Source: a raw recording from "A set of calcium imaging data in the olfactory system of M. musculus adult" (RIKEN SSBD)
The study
In vivo two-photon GCaMP imaging at several levels of the adult mouse olfactory system (sensory neurons, their axon terminals, and mitral/tufted cells), collected to compare activity during nasal airflow and during odors at several dilutions.

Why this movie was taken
It is trial 3 at airflow rate 50 (probably mL/min) in field anterior1, one of repeated trials at rates including 50, 100, 200 and 300. GCaMP (variant not recorded) is in mitral/tufted cell dendrites in glomeruli; it brightens when calcium rises. Both panels show the same 509 x 509 µm field (1.99 µm per pixel). Left: fluorescence in gray, fixed contrast, lightly smoothed. Right: dF/F against the mean of 0-9 s, blurred by 4 µm: black no change, red +30%, yellow +80%, white +150% or more, blue -25%, cyan -50%. There are 104 frames, 0.429 s apart, each a 3-frame running mean, covering 0.0-44.2 s of a 45 s recording. Airflow times are not recorded; onset near 13 s is only an estimate from signal timing in sampled trials of the series, and the end is unknown. There is no motion or bleaching correction and no breathing trace. Single sniffs cannot be resolved, and fast flicker or banding may be aliasing.

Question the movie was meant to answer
Does calcium in the mitral/tufted dendrites change during nasal airflow at this rate, and if so where, when and in which direction?

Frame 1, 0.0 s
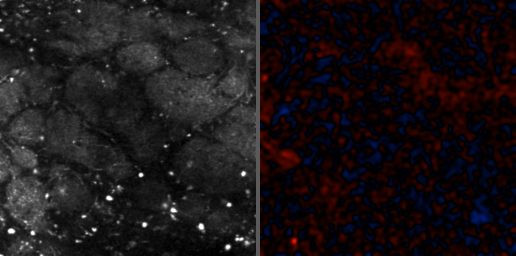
The apical dendrites of mitral and tufted cells fill these glomeruli, the rounded territories roughly 40-160 µm across, with finely textured GCaMP signal packed side by side. The darker seams between them probably hold unlabelled periglomerular cells, glia and vessels, while thin bright processes along some borders look like dendrites skirting the neuropil. The scattered, very bright spots are of uncertain origin and need not report activity.

In other work, each glomerulus collects axons from sensory neurons expressing one odorant receptor. Their glutamate depolarises the dendritic tufts and admits calcium, while periglomerular and short-axon cells restrain the tufts and can lower their calcium. Many sensory neurons also respond to mechanical pressure, so airflow without added odor could excite some glomeruli and, through inhibition, quiet others. This trial tests that at a low flow rate.

The tufts are now near rest, well before the estimated airflow onset. Most glomeruli show only a mottle of small rises and dips around their own baseline. One small glomerulus and a broader patch of neighbouring neuropil sit under 10% above their 0-9 s mean, perhaps from spontaneous or breathing-linked input, though early bleaching or slight motion could do the same. Resting brightness differs between glomeruli, but expression and depth contribute to that as well as calcium.

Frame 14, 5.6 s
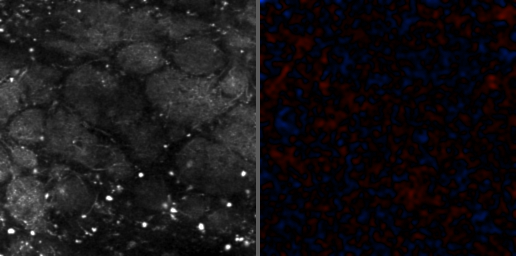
The mitral/tufted tufts remain at rest, their calcium wandering around baseline with no lasting response in any glomerulus. The small glomerulus and the neuropil patch that began slightly high were back near their means within about a second. So quick a return makes gradual bleaching an unlikely cause and fits a brief spontaneous or breathing-linked input, though a scan-start transient or slight motion is still possible.

Glomeruli do not all drift together. Among the bright spots, the small glomerulus nearest the field's edge starts about 6% below its mean, rises to about 7% above it near 2.6 s, then slips back. Around 4 s much of the neuropil dips by a few percent, and one rounded glomerulus stays about 3% low to 5.6 s while tissue around it recovers. All these shifts stay below about 10%. Separate sensory inputs and local inhibition could produce them, but shared dips could also be focus or aliased breathing. An airflow response would have to exceed this range and persist.

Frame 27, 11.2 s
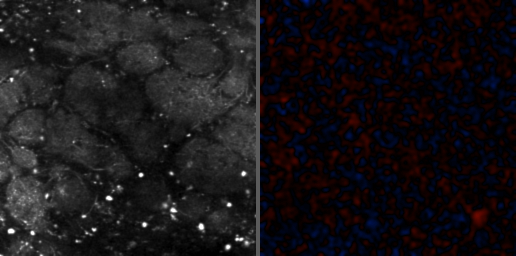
The mitral/tufted tufts are still in spontaneous, glomerulus-by-glomerulus fluctuation. The clearest swing is in the edge glomerulus among the bright spots, noted earlier for its wandering calcium: about 5% high at 7.3 s, 5-7% low at 8.6-9.4 s, slightly above its mean at 10.3 s, then about 7% above it at 11.2 s, nearer 12% in its core. That compact rise spares its neighbours, as expected if tufts sharing one receptor's input are driven together. It is no larger than this glomerulus's own rise near 2.6 s and precedes the estimated 13 s onset, so spontaneous or breathing-linked input is the likelier cause.

Elsewhere, changes of similar size reverse. The rounded glomerulus that was low at 5.6 s recovers by 7.3 s. Several glomeruli on the opposite side of the field dip by 4-6% at 8.6-9.4 s and mostly return by 11.2 s, while a small one beside the large textured glomerulus rises about 7% at 9.9-10.3 s. Weaker input or local inhibition could cause the dips, but focus shifts remain possible.

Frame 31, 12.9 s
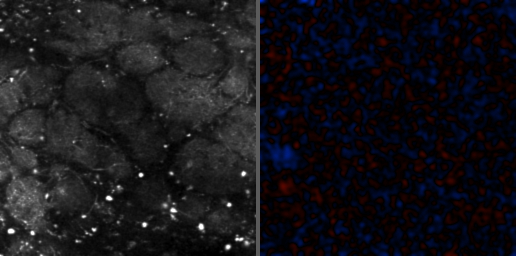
The rise in the edge glomerulus among the bright spots was a passing event. Its tufts stay about 6% raised through 12.0 s, weaken at 12.4 s and are near their mean by 12.9 s, which favours spontaneous or breathing-linked input over a sustained airflow response.

A different glomerulus, the small oval one bordering the bright, speckled glomerulus across the field, now loses calcium. It shows no dip at 11.6 s, drops to about 7% below its mean by 12.0 s and stays there through 12.9 s. A fall that fills one glomerulus and largely spares its neighbours argues against a field-wide focus shift. It was nearly as low at 9.0 s, so this is the same restless glomerulus dipping again rather than a new kind of event. Its tufts probably lost tonic sensory drive or came under periglomerular inhibition, which this recording cannot separate. Nothing yet exceeds the resting range.

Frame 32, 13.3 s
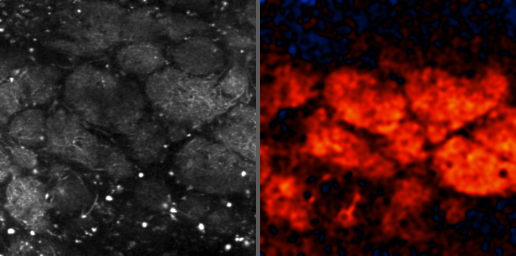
The mitral/tufted tufts of many glomeruli take up calcium together, the first change that clearly exceeds the resting fluctuations. Between 12.9 and 13.3 s, most large glomeruli across the middle of the field go from baseline to roughly 25-35% above it. Because the three-frame mean dilutes a new event, the real rise is probably steeper. In repeat trials of this field the same glomeruli rise in this same frame, so the event is locked to the trial rather than to a spontaneous sniff; airflow is the likely trigger, although its timing was not recorded. In other work, airflow alone excites sensory axons in about half of glomeruli (PMC13116878).

The response follows the neuropil; seams stay dark and the bright spots unchanged, arguing against a brightness artefact or focus shift. It is also selective: two rounded glomeruli near the bright, speckled one stay near baseline, though a curved process bordering one brightens by over 20%. The small oval glomerulus has lost its dip and lies about 7% above its mean, so that dip was transient.

The flat boundary below the silent upper glomeruli may mean those rows were scanned before onset; later frames must show whether they truly lack a response.

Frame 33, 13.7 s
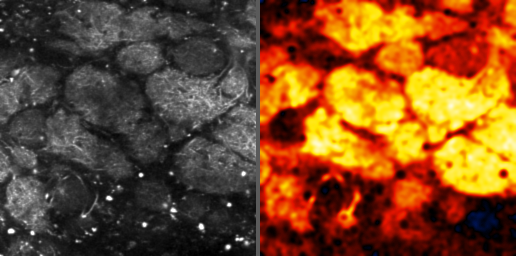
The mitral/tufted tufts are now strongly and widely excited: in most large glomeruli calcium climbs from about 25-35% to 70-95% above baseline in 0.43 s, and the dendritic texture itself brightens. Averaging spreads an abrupt onset over several frames, so this apparent near-tripling need not mean that drive is still growing.

The previously silent upper glomeruli have joined, confirming that the flat boundary was scan timing rather than a delayed biological response. The upper neuropil reaches about 65%, its oval neighbour about 55% and the dim rounded glomerulus beside it only 20-25%, though averaging may still be holding these values back.

Selectivity persists. Two rounded glomeruli reach only about 4-7%, while a process curving around one brightens by nearly 50%; it ends at a bright round body and is probably a dendrite serving another glomerulus. The edge glomerulus among the bright spots is left out, sitting at most 5% below its mean while its neighbours rise. That is within its own resting swings, so it shows missing excitation rather than clear inhibition.

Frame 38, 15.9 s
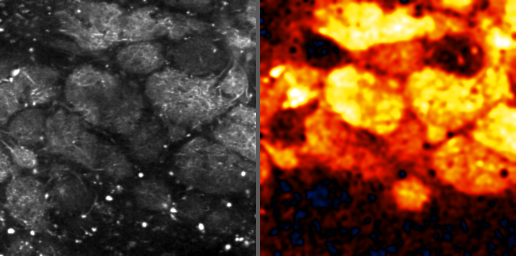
The mitral/tufted tufts reach their peak and then begin to disengage, each glomerulus on its own schedule. Calcium rises to 14.2-14.6 s, when many large glomeruli reach 130-150% or more (150% is the top of the scale), and is falling in most by 15.4 s; frame averaging probably accounts for part of the late climb.

By 15.9 s the upper neuropil and the large central glomerulus still hold about 90%, while the elongated glomerulus below the central one has dropped to about 35%. The dim rounded glomerulus, after peaking near 60%, is below 10%. Such different decays are hard to explain by indicator kinetics alone; adapting sensory input or unequal local inhibition is likely, though whether airflow continues is unknown.

Among the bright spots, one small glomerulus, farther in from the edge one, stays near 60% as its surroundings return to baseline. The edge glomerulus remains unrecruited, within a few percent of its mean. The rounded glomerulus ringed by the curved process also never joined: its core stays within 2-3% of its mean as that process fades, so it neither shares the excitation nor shows clear suppression.

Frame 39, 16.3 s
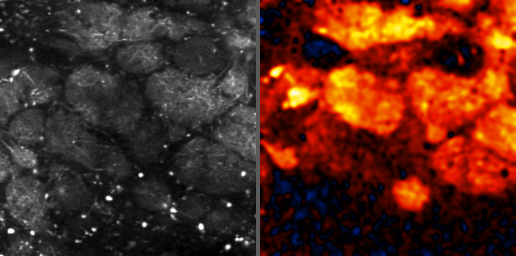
The mitral/tufted tufts are now losing calcium together, and quickly. In 0.43 s the large central glomerulus falls from about 85% to 55% above baseline, the large glomeruli beside it drop by a similar fraction, and the elongated one below approaches baseline at about 12%. A drop this widely shared suggests that common sensory drive has lapsed, leaving the tufts to extrude calcium while GCaMP releases it. In a trial at rate 300 these glomeruli are still strongly raised at this time, so if airflow lasts equally long at both rates, adaptation at this low rate is a better explanation than the end of airflow.

Decay still differs between glomeruli. The small glomerulus among the bright spots loses less, from about 60% to 50%, and a compact patch of dendrites at the field's edge remains above 100%, so some inputs probably outlast others. The two flanks of the central glomerulus also differ, at about 55% and 45%, through unequal drive or because two glomeruli abut.

The dim tissue below the upper neuropil, which had shared weakly in the excitation, slips about 5% below its mean, perhaps through local inhibition or lost tonic input.

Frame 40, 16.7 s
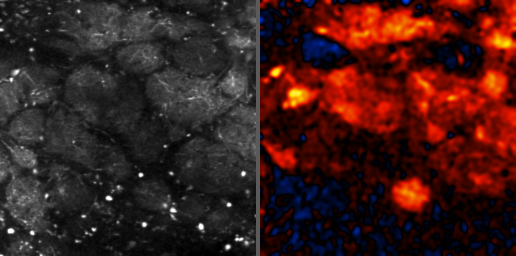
The mitral/tufted tufts keep shedding calcium, and the decline now differs within glomeruli as well as between them. The coarsely textured glomerulus drops from about 45% to 23% above its mean, and the large central one and its counterpart on the far side fall by at least half, consistent with withdrawn drive plus calcium extrusion.

Inside the textured glomerulus, a diagonal process stays near 35% and a compact spot near 50% while the fine neuropil falls below 20%. The process matches a dendrite visible in the fluorescence, so thick dendrites may clear calcium more slowly than thin branches, or particular cells may still be firing. Slight movement could contribute, but no paired dip flanks it.

The compact glomerulus beside it also holds near 50%, and the one among the bright spots barely changes, supporting outlasting input to some glomeruli. The dim tissue below the upper neuropil sinks further, to about 8% below its mean. Persistent inhibition or lost tonic input could explain that.

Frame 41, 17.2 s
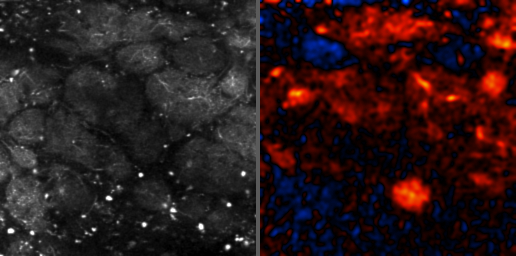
The mitral/tufted tufts are approaching rest: calcium in the large central glomerulus and the upper neuropil more than halves again, to about 10% and 13% above baseline. The compact patch at the field's edge falls as steeply, from about 80% to 50%. Having been above 100% at 16.3 s, it now looks less like a site of outlasting input than one decaying from a higher level.

The small glomerulus among the bright spots is different, losing little and staying near 40% while its surroundings sit at baseline. Its tufts probably still receive input, or are slow to repolarise.

In the coarsely textured glomerulus, the diagonal dendrite stays near 30% and one compact spot near 50% as the fine neuropil drops below 10%. Slow clearance from thick dendrites or continued firing of particular cells still fits.

The dim tissue below the upper neuropil reaches about 10% below its mean. The dim rounded glomerulus, after its modest response, slips just below its mean, and the unrecruited one ringed by the curved process is about 5% low. Only the first clearly exceeds the resting range; lingering inhibition or reduced tonic drive could explain it.

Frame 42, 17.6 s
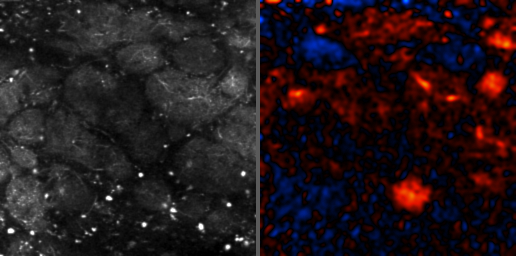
Most mitral/tufted tufts have almost finished returning to rest, and the decline is slowing. The upper neuropil falls from about 13% to 7% above its mean, the large central glomerulus to about 5%, and the elongated one below it wavers around baseline. This slowing fits calcium extrusion and GCaMP unbinding after the shared drive has lapsed.

What remains is local. The small glomerulus among the bright spots still holds 35-40% in its core, having lost little while the large glomeruli emptied, so prolonged input or slow repolarisation remains likely there. The compact glomerulus beside the textured one eases only slightly, to about 30%. On the opposite side of the field, a small cluster of bright dendrites shrinks to a core near 30% as its surroundings fade, much as the textured glomerulus keeps its diagonal process, so slow clearance from thicker dendrites becomes more plausible.

The dim tissue below the upper neuropil stays about 12% low. It falls by about 8-13% at this time in all four trials at this rate, so this is a real suppression rather than drift. In other work, falling mitral/tufted calcium usually accompanies falling glutamate input (PMC8059884), so lost tonic drive is at least as likely as direct inhibition. Several lower glomeruli sit only 4-6% below their means.

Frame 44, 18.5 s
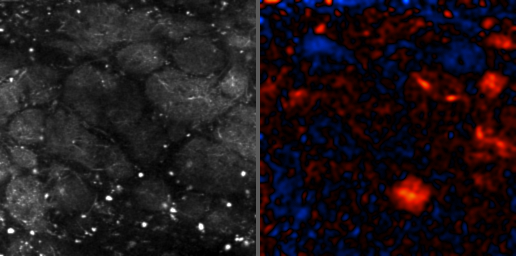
The shared response has nearly drained from the mitral/tufted tufts, leaving calcium in a few separate glomeruli and dendrites. The upper neuropil and the large central glomerulus are within 2-3% of baseline. The small glomerulus among the bright spots still holds 35-40% in its core. With no decay over nearly a second, continued input or sustained depolarisation now explains it better than slow calcium clearance.

At the field's edge below the compact glomerulus, a branching dendrite and the neuropil around it rise slightly by 18.5 s, from about 17% to 22%. That suggests weak renewed drive to that glomerulus. The textured glomerulus's diagonal process and compact spot fade only slowly, to about 18% and 34%, so slow clearance and persistent firing of particular cells both remain possible.

The dim rounded glomerulus, weakly recruited earlier, is now about 6-7% low across most of its neuropil, consistent with inhibition or lost tonic drive after its response. The one ringed by the curved process recovers to within 2% of its mean, which makes bleaching an unlikely cause of its small dip. The dim tissue below the upper neuropil stays about 10% low.

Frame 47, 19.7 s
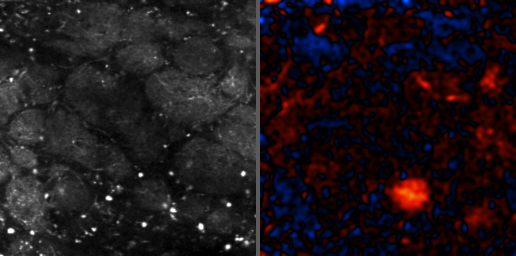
The mitral/tufted tufts are losing most of the activity left over from the shared response, while one glomerulus stays engaged and another begins to rise. The small glomerulus among the bright spots holds about 35-40% above its mean, if anything slightly higher, so continued input or sustained depolarisation remains likely. The edge glomerulus, which swung up and down at rest and was left out of the shared response, climbs to about 9% by 19.3 s and 12% by 19.7 s. Its neighbours remain flat, which suggests separate sensory drive, though the rise barely exceeds its resting fluctuations.

The compact glomerulus beside the textured one fades from about 24% to 13%. The branching dendrite at the field's edge halves to about 11%, so any renewed drive there was brief. The textured glomerulus's diagonal process dims gradually too, to about 12%, making slow clearance from thick dendrites more plausible than persistent firing.

The dim rounded glomerulus recovers to about 3% below its mean and its oval neighbour dips by 2-3%; the dim tissue below the upper neuropil stays 7% low. Weak inhibition or lost tonic drive could explain these.

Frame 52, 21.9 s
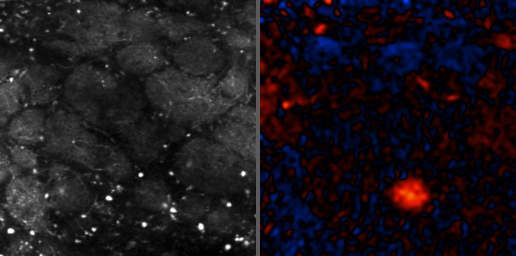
The mitral/tufted tufts are mostly at rest, but the small glomerulus among the bright spots stays engaged, holding about 30-40% above its mean throughout. Some five seconds after the shared decline began, this far outlasts plausible GCaMP decay, so continued sensory input or sustained depolarisation remains the best reading. The same glomerulus stays 30-40% raised at this time in the other trials at this rate, so its persistence is part of the evoked response.

The edge glomerulus fades to near baseline by about 21.5 s, a brief rise little larger than its resting fluctuations. The compact glomerulus beside the textured one holds near 12-15% until 21.5 s, then drops to about 6%, while a patch at the field's edge above it rises to about 15%. Such independent changes suggest separate inputs rather than a shared drive.

The oval glomerulus, strongly recruited by the shared response, now undershoots to about 6% below its mean across most of its neuropil, and its dim rounded neighbour is about 5% low. Lingering lateral inhibition or lost tonic drive could explain both. The textured glomerulus's diagonal process continues to dim slowly.

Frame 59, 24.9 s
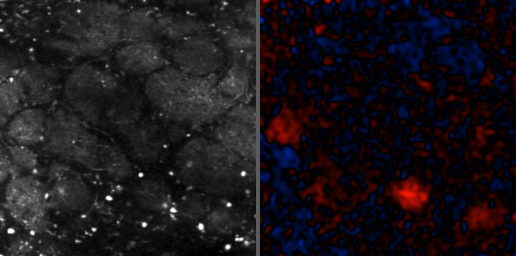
The mitral/tufted tufts show no new shared response; instead, individual glomeruli change calcium on their own schedules. The small glomerulus among the bright spots eases from about 33% to 23% above its mean, so its prolonged input or depolarisation is starting to wane. The edge glomerulus rises again from 22.7 s, reaches about 18% at 24.0 s, then slips to 12%, a transient larger than its resting swings and suggesting intermittent drive.

Across the field, the rounded glomerulus that barely responded at onset builds from about 4% at 22.7 s to 11% by 24.9 s, filling its own territory. It begins a similar late climb in other trials; at rate 300 it does so near 24 s, just as that trial's long shared response collapses. A response to the end of airflow is therefore plausible, though unproven. The small oval glomerulus abutting it is about 5% low at 22.3 s, recovers, then falls to 8% below its mean, swings within its resting range.

The oval glomerulus beside the upper neuropil and the dim tissue there largely recover, consistent with fading inhibition or returning tonic drive, while the dim rounded glomerulus stays about 4% low.

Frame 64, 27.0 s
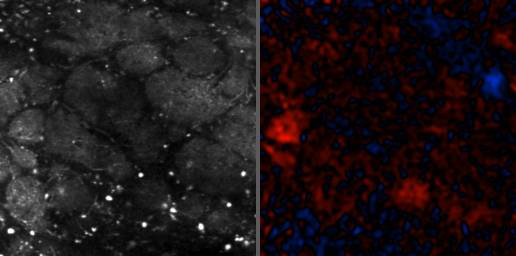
Individual glomeruli keep changing on their own schedules, but two abutting glomeruli now gain calcium close together. The rounded one strengthens from about 11% to 20% above its mean by 25.7-26.6 s. In the other trials at this rate it is raised by a similar amount at this time, so this is probably a delayed evoked response, perhaps to the end of airflow, rather than chance activity. Its small oval neighbour swings from about 8% below its mean to about 20% above by 26.2-26.6 s, then falls to about 11% by 27.0 s. The seam between them stays dark, so their tufts probably receive separate but overlapping drive. The neighbour's swing varies between trials and that glomerulus is restless even before onset, so it may be spontaneous.

The compact glomerulus beside the textured one goes the other way, falling from near baseline at 25.7 s to about 12% below its mean by 27.0 s. A loss confined to one territory suggests local inhibition or lost tonic drive rather than a focus shift. The dim tissue below the upper neuropil, long suppressed, rises to about 7% above its mean.

The small glomerulus among the bright spots eases to about 13%, so its prolonged drive is waning.

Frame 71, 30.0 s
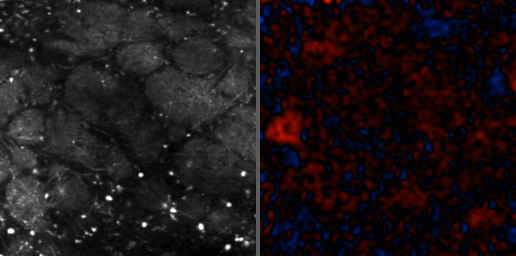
The mitral/tufted tufts in the small glomerulus among the bright spots finally disengage. Their calcium holds near 15% above the mean until 28.7 s, then falls to about 6% by 30.0 s, ending a decline that has run since about 22 s. The other trials at this rate follow the same slow course, so sustained input or depolarisation ebbing over several seconds fits better than an abrupt lapse.

The two abutting glomeruli across the field separate again. The rounded one eases from about 19% to 14% above its mean, while its small oval neighbour loses its transient by 27.9 s and then sits within about 4% of its mean. Raised and resting states across one seam argue for separate drive; a dip this small needs no inhibition.

The compact glomerulus beside the textured one is still about 11% low at 27.5 s, then recovers to within 2% of its mean by 29.2-29.6 s. Such reversibility favours transient inhibition or a pause in tonic drive over bleaching. The dim tissue below the upper neuropil, suppressed until about 25 s, now stands about 5-13% above its mean, as if released from suppression. No shared response returns.

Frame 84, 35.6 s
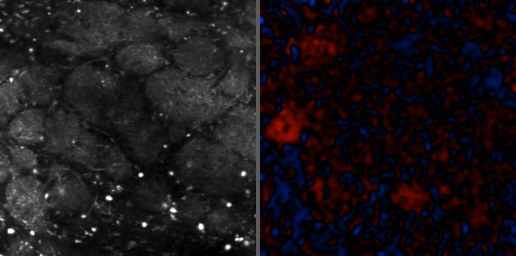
The mitral/tufted tufts stay in glomerulus-by-glomerulus activity, and two glomeruli among the bright spots take turns. The edge one climbs from about 9% to 18% above its mean by 30.9 s, stays near 15% at 31.7 s, then fades to baseline by 33.5-33.9 s. This further transient supports intermittent drive there. The small glomerulus that had disengaged is near its mean at 31-32 s and again at 33.9 s, then rises to about 10% by 35.6 s. Its input may have briefly resumed, although the rise is only about twice its resting swings.

Across the field, the rounded glomerulus dips to about 7% around 34 s and recovers to 14%, so its drive persists but varies. Its small oval neighbour rises to about 9% at 31 s and again near 33.5 s, within its usual range.

The compact glomerulus beside the textured one falls again to about 11% below its mean at 30.9 s and recovers only partly, suggesting recurring inhibition or unsteady tonic drive. The dim tissue below the upper neuropil stays 7-10% high, a slow rebound from its earlier suppression.

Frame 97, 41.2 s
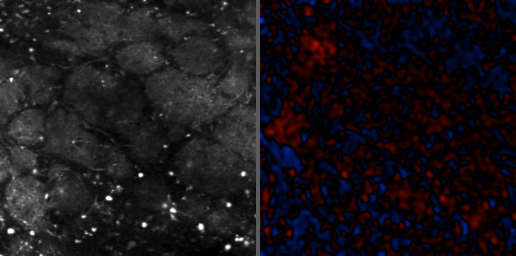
The mitral/tufted tufts stay in local activity with no second shared response, and the clearest event is a reversal in the small oval glomerulus abutting the rounded one. Its calcium rises from slightly low to about 10% above its mean by 36.9-37.3 s, as the rounded glomerulus drops from roughly 14% to 6%. By 38.6-39.5 s the oval one is about 10% low while the rounded one stays about 5% raised; it eases at 40.3 s and is 7-8% low at 41.2 s. Mutual inhibition could contribute to these opposed swings, but both were modestly raised at 36.5 s and the oval one swings nearly this far at rest, so separately fluctuating drive is as likely.

Among the bright spots, activity passes from the small glomerulus, near its mean by 36.5 s, to the edge one, which reaches about 12% then and fades by 38.2 s. The compact glomerulus beside the textured one dips again to about 10% low at 37.3 s, and soon recovers, supporting recurring pauses or inhibition.

The dim tissue at the upper neuropil's flank, the same territory that was suppressed after the shared response, holds about 5-12%, a lasting rebound or steadier input, though slow drift is possible.

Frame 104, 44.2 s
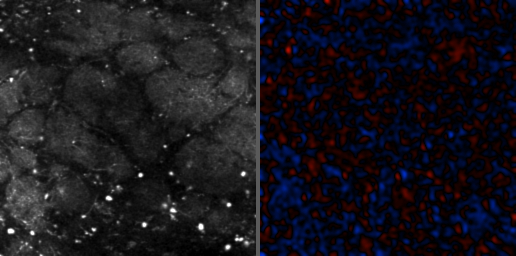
The mitral/tufted tufts end the recording near rest, as the last local activity lapses. The rounded glomerulus, raised since about 24 s, holds near 8% until 43.3 s, then reaches baseline by 44.2 s; its small oval neighbour stays about 8% low until 42.0 s, then partly recovers. That recovery begins before the rounded one falls, which favours separate drive over inhibition from it.

The edge glomerulus among the bright spots rises again to about 8% at 42.0 s, within its resting range, and fades by 43.3 s. The dim tissue at the upper neuropil's flank also returns towards its mean, so its rebound was not permanent. The dim rounded glomerulus swings from slightly low to about 5% high.

Broad, faint dips at the end could reflect reduced tonic drive, drift or bleaching. The shared, selective excitation at 13-18 s is the clearest airflow response, since it recurs in the same frame in repeat trials. The small glomerulus's prolonged signal and the rounded glomerulus's late rise recur there too, so they are probably also evoked. The smaller swings of the small oval and edge glomeruli resemble background activity. Unrecorded airflow timing still leaves the cause inferred.

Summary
Each glomerulus pools sensory axons expressing one odorant receptor (known from other work). Those axons excite mitral/tufted dendrites, while local interneurons restrain them. Until 12.9 s, individual glomeruli drifted independently, with brief swings below about 10%. At 13.3 s, many mitral/tufted tufts took up calcium together. The response reached 70-95% above baseline in most large glomeruli by 13.7 s and peaked at 130-150% or more at 14.2-14.6 s.

Recruitment was selective: two rounded glomeruli rose by only about 5-17%, and the edge glomerulus among the bright spots was left out. Calcium drained quickly between 15.4 and 17.6 s. Dim tissue below the upper neuropil then fell about 12% below its mean, and the oval and dim rounded glomeruli later undershot by 5-8%. One small glomerulus stayed raised, declining slowly until about 29 s. From about 24 s a rounded glomerulus rose to about 20% and the dim tissue rebounded, while a few others swung by 10-20%; most were near rest by 44.2 s. Baseline fluorescence returned largely to its starting pattern, and the tissue shifted by only about 0.5 µm, so lasting bleaching or drift was small.

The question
Yes, with airflow as the probable cause. Dendritic calcium clearly changes: 13.3-14.6 s shows a large, mainly upward response in most large glomeruli, against the quiet baseline at 0.0 s. The 13.7 s frame shows where, including the glomeruli that fail to respond. The 17.6 s frame shows the decline and the suppressed dim tissue. That suppression is small, but it recurs in all four trials at this rate and exceeds resting noise, so it is probably real.

Onset falls in the same frame in three other trials at this rate and in single trials at rates 100 and 300, which makes a spontaneous sniff or arousal an unlikely cause. At rate 300 the large glomeruli stay near 60% until about 22 s and collapse by 24.5 s. If airflow lasts equally long at every rate, it ran until about 23 s here, and the early decline is adaptation at a low rate rather than the end of flow. The movie alone cannot prove this, because flow and breathing were not recorded. Response duration seems to grow with rate, but one trial each at 100 and 300 is thin evidence.

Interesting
First, the rounded glomerulus abutting the small oval one, nearly silent at 13.7 s, was raised from about 24 to 43 s. The same late rise appears in the other trials at this rate, and at rate 300 it is larger and starts as the shared response collapses. This may be a response to airflow ending or release from inhibition. The pattern is clear, the cause is not. Recording the flow, varying its duration and imaging the axon terminals would test it.

Second, the small glomerulus among the bright spots stayed raised for over ten seconds after its neighbours emptied, in every trial at this rate, which suggests prolonged input or sustained depolarisation. Glutamate imaging or blocking sensory transmission would separate the causes.

Third, the dim tissue went from weak excitation to suppression until about 25 s, then to a rebound of about 10%. In other work, falling mitral/tufted calcium usually accompanies falling glutamate input (PMC8059884), so lost sensory drive is as likely as direct inhibition.

Fourth, a diagonal dendrite in the textured glomerulus outlasted its fine neuropil after 16.7 s. Slow clearance in thick dendrites is likely, but persistent firing of one cell is possible. Confidence is moderate; sparse labelling with faster imaging or somatic recording could decide.

